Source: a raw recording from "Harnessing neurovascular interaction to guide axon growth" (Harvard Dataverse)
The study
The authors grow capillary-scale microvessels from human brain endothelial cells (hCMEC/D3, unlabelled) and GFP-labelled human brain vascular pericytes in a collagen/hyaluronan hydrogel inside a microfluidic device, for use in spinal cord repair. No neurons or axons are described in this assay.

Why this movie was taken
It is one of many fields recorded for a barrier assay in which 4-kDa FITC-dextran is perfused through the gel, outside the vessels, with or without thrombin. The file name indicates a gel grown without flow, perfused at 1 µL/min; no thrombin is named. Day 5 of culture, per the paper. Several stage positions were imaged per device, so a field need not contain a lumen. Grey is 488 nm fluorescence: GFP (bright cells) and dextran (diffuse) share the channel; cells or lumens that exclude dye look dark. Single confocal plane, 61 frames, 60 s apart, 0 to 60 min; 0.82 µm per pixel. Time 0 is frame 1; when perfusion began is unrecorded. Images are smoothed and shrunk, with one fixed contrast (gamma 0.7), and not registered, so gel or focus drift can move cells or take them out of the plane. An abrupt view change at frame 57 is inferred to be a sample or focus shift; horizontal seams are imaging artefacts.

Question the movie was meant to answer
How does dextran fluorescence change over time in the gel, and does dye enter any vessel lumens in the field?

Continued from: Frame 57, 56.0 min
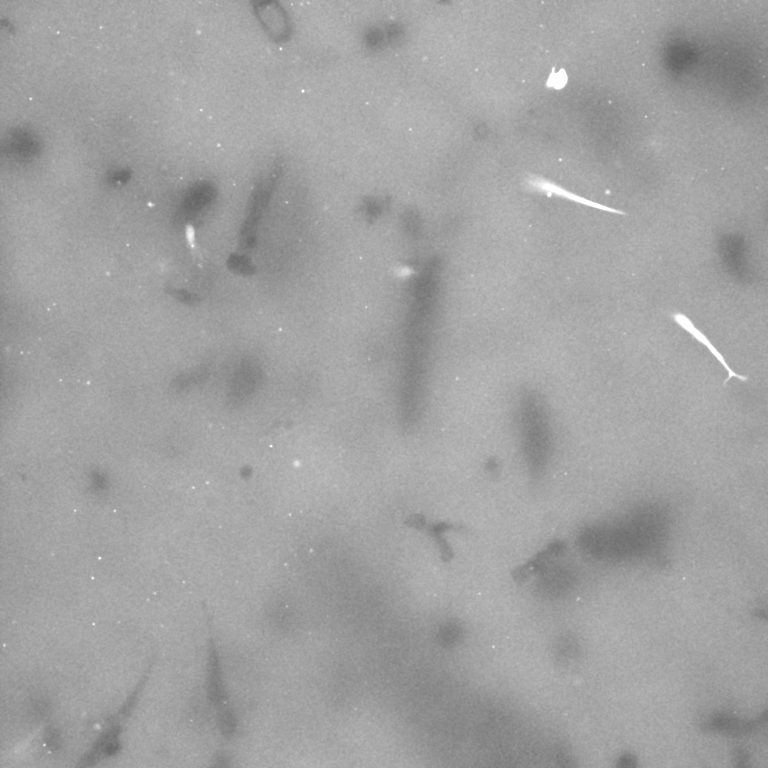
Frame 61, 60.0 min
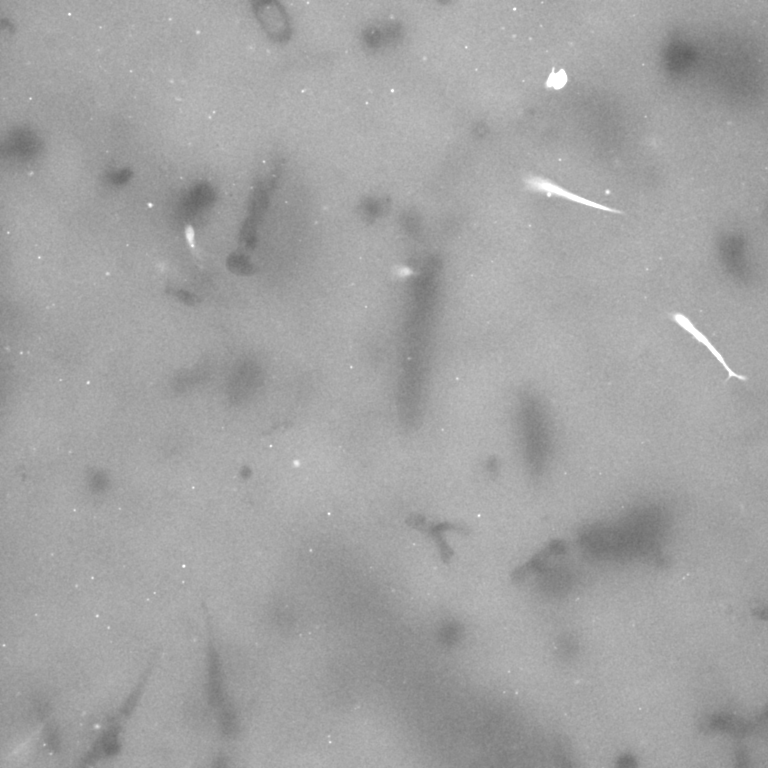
The gel and its cells are stable in the new plane. The matrix rises by only about 1% over these four minutes, as expected if dextran is near balance between supply and loss, though so short a stretch at a new depth cannot prove it.

The spindle-shaped, branched and rounded dark cells keep their outlines and still exclude dye. The two elongated GFP pericytes stay put, away from any evident vessel wall; a fine side branch at one forked tip fades slightly, probably through focal drift rather than retraction. The small ring at the upper edge keeps a core about 13% dimmer than the gel, but its filling was never seen.

Over the hour, dextran loaded quickly, nearly evened out within about ten minutes, rose ever more slowly, and levelled off from about 46 min. No lumen clearly stayed dark or filled late. The oblique band's upper core stayed at about nine-tenths of the gel's brightness throughout, which fits free exchange. But the dark interiors of intact cells also brightened in step with the gel, so out-of-focus glow prevents calling the band a leaky vessel.

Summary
Human brain endothelial cells and pericytes share a permeable gel here. Small dextran moves through the gel's mesh, while intact cell membranes and a sealed endothelial wall should hold it back. At 0 min the gel glowed faintly, with a roughly sevenfold gradient across the field. Dextran loaded fastest from 2 to 5 min, nearly evened out by about 9 min, then rose ever more slowly and levelled off from about 46 min to 55 min. Supply and loss may have balanced, or delivery may have tailed off.

Dark cells, probably mostly endothelial, excluded dye throughout. One group about 200–250 µm long showed dark borders around pale cores from the start, more clearly from 4 min; its upper core stayed at about nine-tenths of the gel's brightness. The bright GFP pericytes lay apart from it and did not visibly migrate. Two fainter ones sank into the dextran glow, and dark lines then marked their places, probably the pericytes themselves excluding dye. At 56 min the view jumped to another depth, so the dimmer gel and new cells are not a biological response.

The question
The movie answers the gel part well, but the lumen part only partly. With the display curve undone, mean gel fluorescence rose nearly eightfold from 0 to 5 min, by 35% to 9 min, 29% to 16 min, 17% to 24 min, 12% to 32 min and 9% to 40 min. It gained about 3% more by 46 min, then stayed within about 1% to 55 min. Frames from 56 min cannot extend the curve.

No lumen clearly excluded dye or filled late. The upper ringed core tracked the gel without lag, which fits a leaky or open lumen, gel between cells, or out-of-focus glow. Glow is a real rival: interiors of dye-excluding cells also rose in step with the gel, mostly at 60–75% of it. The small ring at 56–60 min has a core about 13% dimmer than the gel and no loading history. Dye entry into a vessel is therefore unproven, and permeability cannot be measured here.

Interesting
1. The dark-bordered group ends bluntly around a pale core, with borders about 20 µm apart. It could be an early tube whose wall has not sealed, or a loop of cells around gel. The ring is fairly certain, the lumen uncertain. A leaky wall would be plausible, because hCMEC/D3 layers form only moderately restrictive barriers, with little claudin-5 (PMC7449095). Z-stacks with CD31, ZO-1 and collagen IV staining would test this, alongside a dye too large to cross leaky junctions.

2. The angular cells contain pale clefts within dark bodies (24 and 48 min). These could be gaps between cells, or vacuoles, which in other endothelial cultures fuse to form lumens (PMC5598984). Confidence is low, because focus alters their shape. Membrane labelling and high-resolution stacks during dextran loading would separate open gaps from internal compartments.

3. The bright GFP pericytes in both planes show no evident wrapping of endothelial structures, but a faint one reaches toward a large dark mass, and its path later turns dark. Weakly labelled pericytes can thus be mistaken for endothelial threads, so contact may be under-counted. Recruitment could also be poor in this static gel. A separate pericyte colour and 3D pericyte-to-endothelium distances, with and without flow, would test it. In other cultures five endothelial factors, including PDGF-BB, recruit pericytes together, and blocking PDGF-BB alone has only a partial effect (PMC9441561).

